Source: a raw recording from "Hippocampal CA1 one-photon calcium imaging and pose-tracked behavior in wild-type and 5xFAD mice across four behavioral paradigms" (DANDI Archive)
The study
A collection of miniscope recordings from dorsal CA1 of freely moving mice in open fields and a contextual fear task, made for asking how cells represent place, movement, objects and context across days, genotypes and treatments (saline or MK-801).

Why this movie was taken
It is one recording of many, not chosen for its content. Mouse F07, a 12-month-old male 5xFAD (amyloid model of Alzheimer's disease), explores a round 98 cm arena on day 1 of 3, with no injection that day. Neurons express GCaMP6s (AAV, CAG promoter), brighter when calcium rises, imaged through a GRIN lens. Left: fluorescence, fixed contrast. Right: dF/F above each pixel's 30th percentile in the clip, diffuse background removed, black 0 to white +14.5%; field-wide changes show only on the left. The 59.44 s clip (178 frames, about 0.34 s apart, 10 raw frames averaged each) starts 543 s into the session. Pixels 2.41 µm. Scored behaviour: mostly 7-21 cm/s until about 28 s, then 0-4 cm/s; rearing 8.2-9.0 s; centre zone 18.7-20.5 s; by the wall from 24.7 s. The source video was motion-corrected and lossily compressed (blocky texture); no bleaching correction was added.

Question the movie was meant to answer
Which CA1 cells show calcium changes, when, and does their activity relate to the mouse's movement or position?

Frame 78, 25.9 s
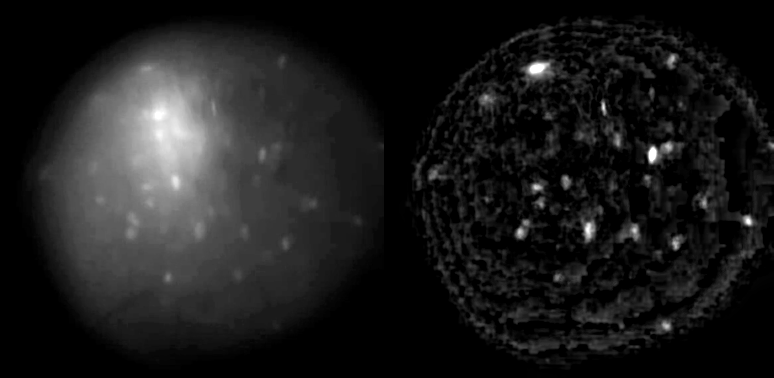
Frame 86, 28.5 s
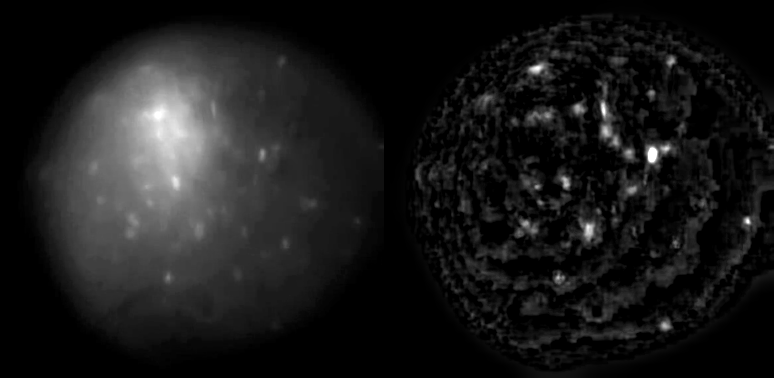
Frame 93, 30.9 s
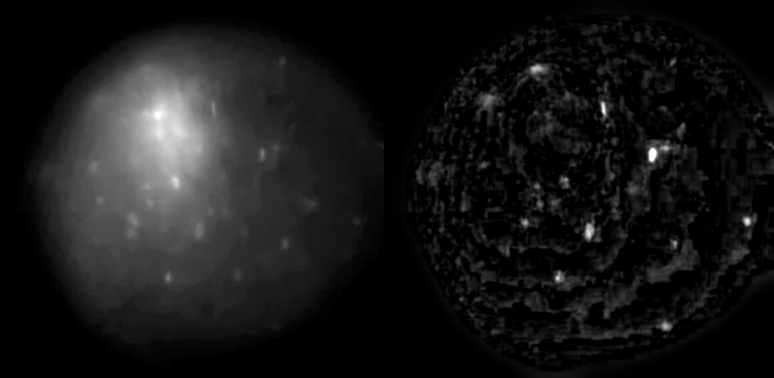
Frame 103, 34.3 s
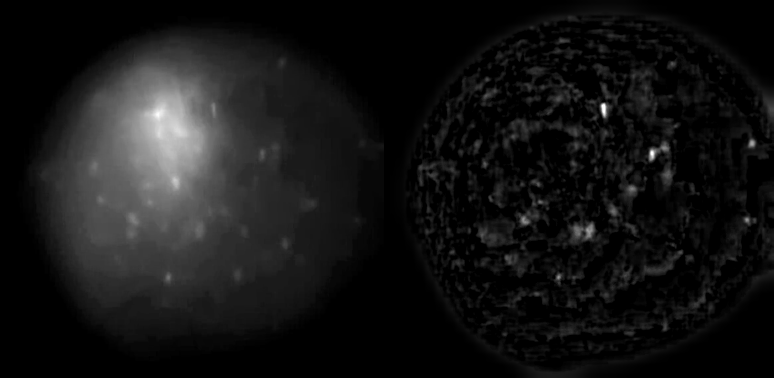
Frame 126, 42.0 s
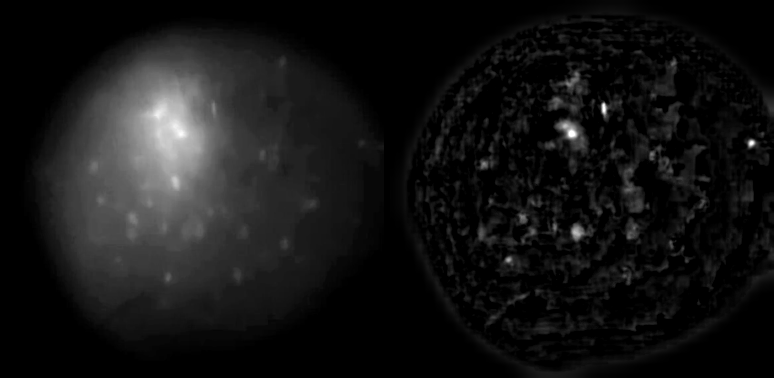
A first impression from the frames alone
The set of sustained cells is replaced several seconds after the mouse slows, not at the slowing itself. Seen: speed falls at about 28 s, but much of the change in long-lasting cells falls at about 31-38 s. The soma at the patch's lower end, visible through most of the run, is faint at 32.2 s and not evident at 33.9 s. The second outer-edge cell gives way to the first near 33 s. The mid-field soma yields to its neighbour between 33 and 38 s. The neuron above the original brightest soma loses most of its signal. The new members then stay up for many seconds. Inference: CA1 may hold one sustained set while moving and exchange it for another over several seconds of immobility, more slowly than one GCaMP6s decay (about 1-3 s here) would require. Rivals: staggered independent decays, a slow focus change (fine contrast fell by about a tenth), or small movements along the wall.

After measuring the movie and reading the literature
Brain cells change over gradually around a stop
Around the time this mouse stopped running, 19 of 56 measured hippocampal cells dimmed and 14 brightened at scattered times over about 18 seconds, some too late to be explained by slow fading of the calcium dye, but nothing shows that one group was swapped for another as a unit or that stopping caused it.

The mouse runs until about 28 s and then stays nearly still by the wall. The first reader proposed that CA1 keeps one sustained set of cells in running and exchanges it for another several seconds into rest. That needs a significant population change after the stop, later than indicator decay allows, repeated at other stops. The first came out against it, the second is mixed, and the third cannot be run.

The turnover itself is seen. Of 56 cells, 19 dim and 14 brighten, at times scattered from 24 to 42 s; the edge and mid-field pairs change as described. Motion and repeated frames do not explain it. The display exaggerates one loss: the lower-patch soma keeps most of its contrast when it vanishes from the dF/F panel, and the original brightest soma had been fading since 20 s.

There is no established moment of exchange. The contrast change at 33.4 s has p=0.06-0.07, and it coincides with a second field dimming and a fall in static-texture gain. Raw deconvolution moves the strongest change to 27.4 s, at slowing (p=0.005-0.013 at tau 4-7 s), but this is not significant after gain correction (p=0.23-0.61). With recently active cells also removed, the peak is at about 32.5 s and again not significant (p=0.75-0.96). The time therefore depends on the correction.

Decay explains only part of the lag. An isolated event decays with tau 4.4 s and another with 6.9 s, while six automatic fits have median 2.5 s. If drive ended at 28.4 s, these values would account for 7, 11 and 5 of 19 falls respectively; 8 of 19 are later than any of them. Rising cells cannot be delayed by decay, and 12 of 14 cross after 30 s. They show no common changepoint (p=0.58-0.94), so independent recruitment is enough.

My conclusion is a staggered turnover around arrival and stopping, blurred by decay and dimming. A shared switch at slowing and a delayed exchange are both unproven. Whether stopping, place, heading or arousal drives it is untested, as is any amyloid effect. Of five other movies, only one has a usable slowing and its result is unstable.

The nearest paper I opened reports replay content changing 10-15 s after rats stop (PMC5697915); run- and rest-preferring cells are known (PMC9744181). What remains new is late, gradual change in some cells at one stop.

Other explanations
1. Drive changes together at slowing; lag is only decay (about 20%). For: raw deconvolution peaks at 27.4 s, 88% of bootstraps in 25-30 s at tau 4-6; sustained falling cells alone also peak at 27.4 s. Against: that subset is p=0.12-0.21 raw, 0.98-1.00 gain-corrected; after gain correction and removal of 4 recent-burst cells the remaining 52 peak at 32.4-32.7 s, p=0.75-0.96; 8 of 19 falls are too late; decay cannot delay rises.
2. Delayed exchange of two ensembles (about 10%). For: contrast peak 33.4 s, pairs trading places, median drive in falling cells 0.4-0.6 at 28.5-31 s and near zero by 33-36 s (tau 2.5-4.5), while rising cells reach 0.7-1.0 at 33-36 s. Against: no significant changepoint; the 33-36 s period is also the second dimming.
3. Focus or brightness as sole cause (under 5%). Against: cells change in opposite directions and static texture between adjacent 4 s blocks correlates 0.95-0.98.
4. Position, heading or arrival at the wall (24.7 s) rather than stopping: not separable in one stop; compatible with all of the above.
5. 5xFAD effect: untested. Long decays also occur in the two wild-type clips (median tau about 8 s).

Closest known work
Nearest opened: PMC5697915 (opened), rats: CA1 replay content stays task-engaged for 10-15 s after stopping, then changes sharply. Same: a change during immobility after a delay. Differs: spikes and replay content, not sustained calcium cells.
PMC9744181 (opened): high- and low-mobility CA1 cells by miniscope in an open field. Same kind of cell and setting; differs: averages without stop-aligned timing.
PMC6435325 (opened): higher CA1 calcium event rates in running than quiet wakefulness. Differs: no delayed exchange.
PMC13400744 (opened): CA1 place cells keep encoding place in immobility, a subset modulated by arousal. Differs: head-fixed, no exchange latency.
PMC5037107 (Kay et al. 2016): not open, known only from its citation. PMC12405281 (one-photon 5xFAD): not opened.
Left as new: only the late, gradual component in this single stop, which is not established as an ensemble effect.

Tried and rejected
I first read the lag as mainly indicator decay. The per-cell test came out against that: 7 of 19 falls at the isolated-event tau (11 of 19 at the longest), and none of the rises, can be explained so. I no longer call the lag an artefact.
Also tried: three normalisations, regression on brightness, sharpness and time, AR(1) deconvolution at tau 2-7 s, circular-shift nulls, cell bootstraps. Dividing by instantaneous background and deconvolving gives 32.7 s (p=0.52) at tau 3 and 38.1 s (p=0.57) at tau 6. The synthetic control recovered simulated switches at 28 and 33.5 s after deconvolution, but undeconvolved peaks were unreliable, and even tau 4 on tau 3 data sometimes failed (10th percentile 15.9 s); it did not simulate the brightness change.
Could processing produce it? Averaging 10 frames (0.34 s) cannot make a lag of seconds. Clipping and diffuse-background subtraction in the right panel did exaggerate one disappearance. Brightness change can shift times. The 59 s excerpt fixes the before/after windows and excludes other stops.
Missing: multiple stops, position tracks, spikes and WT-5xFAD comparison cannot be tested here.

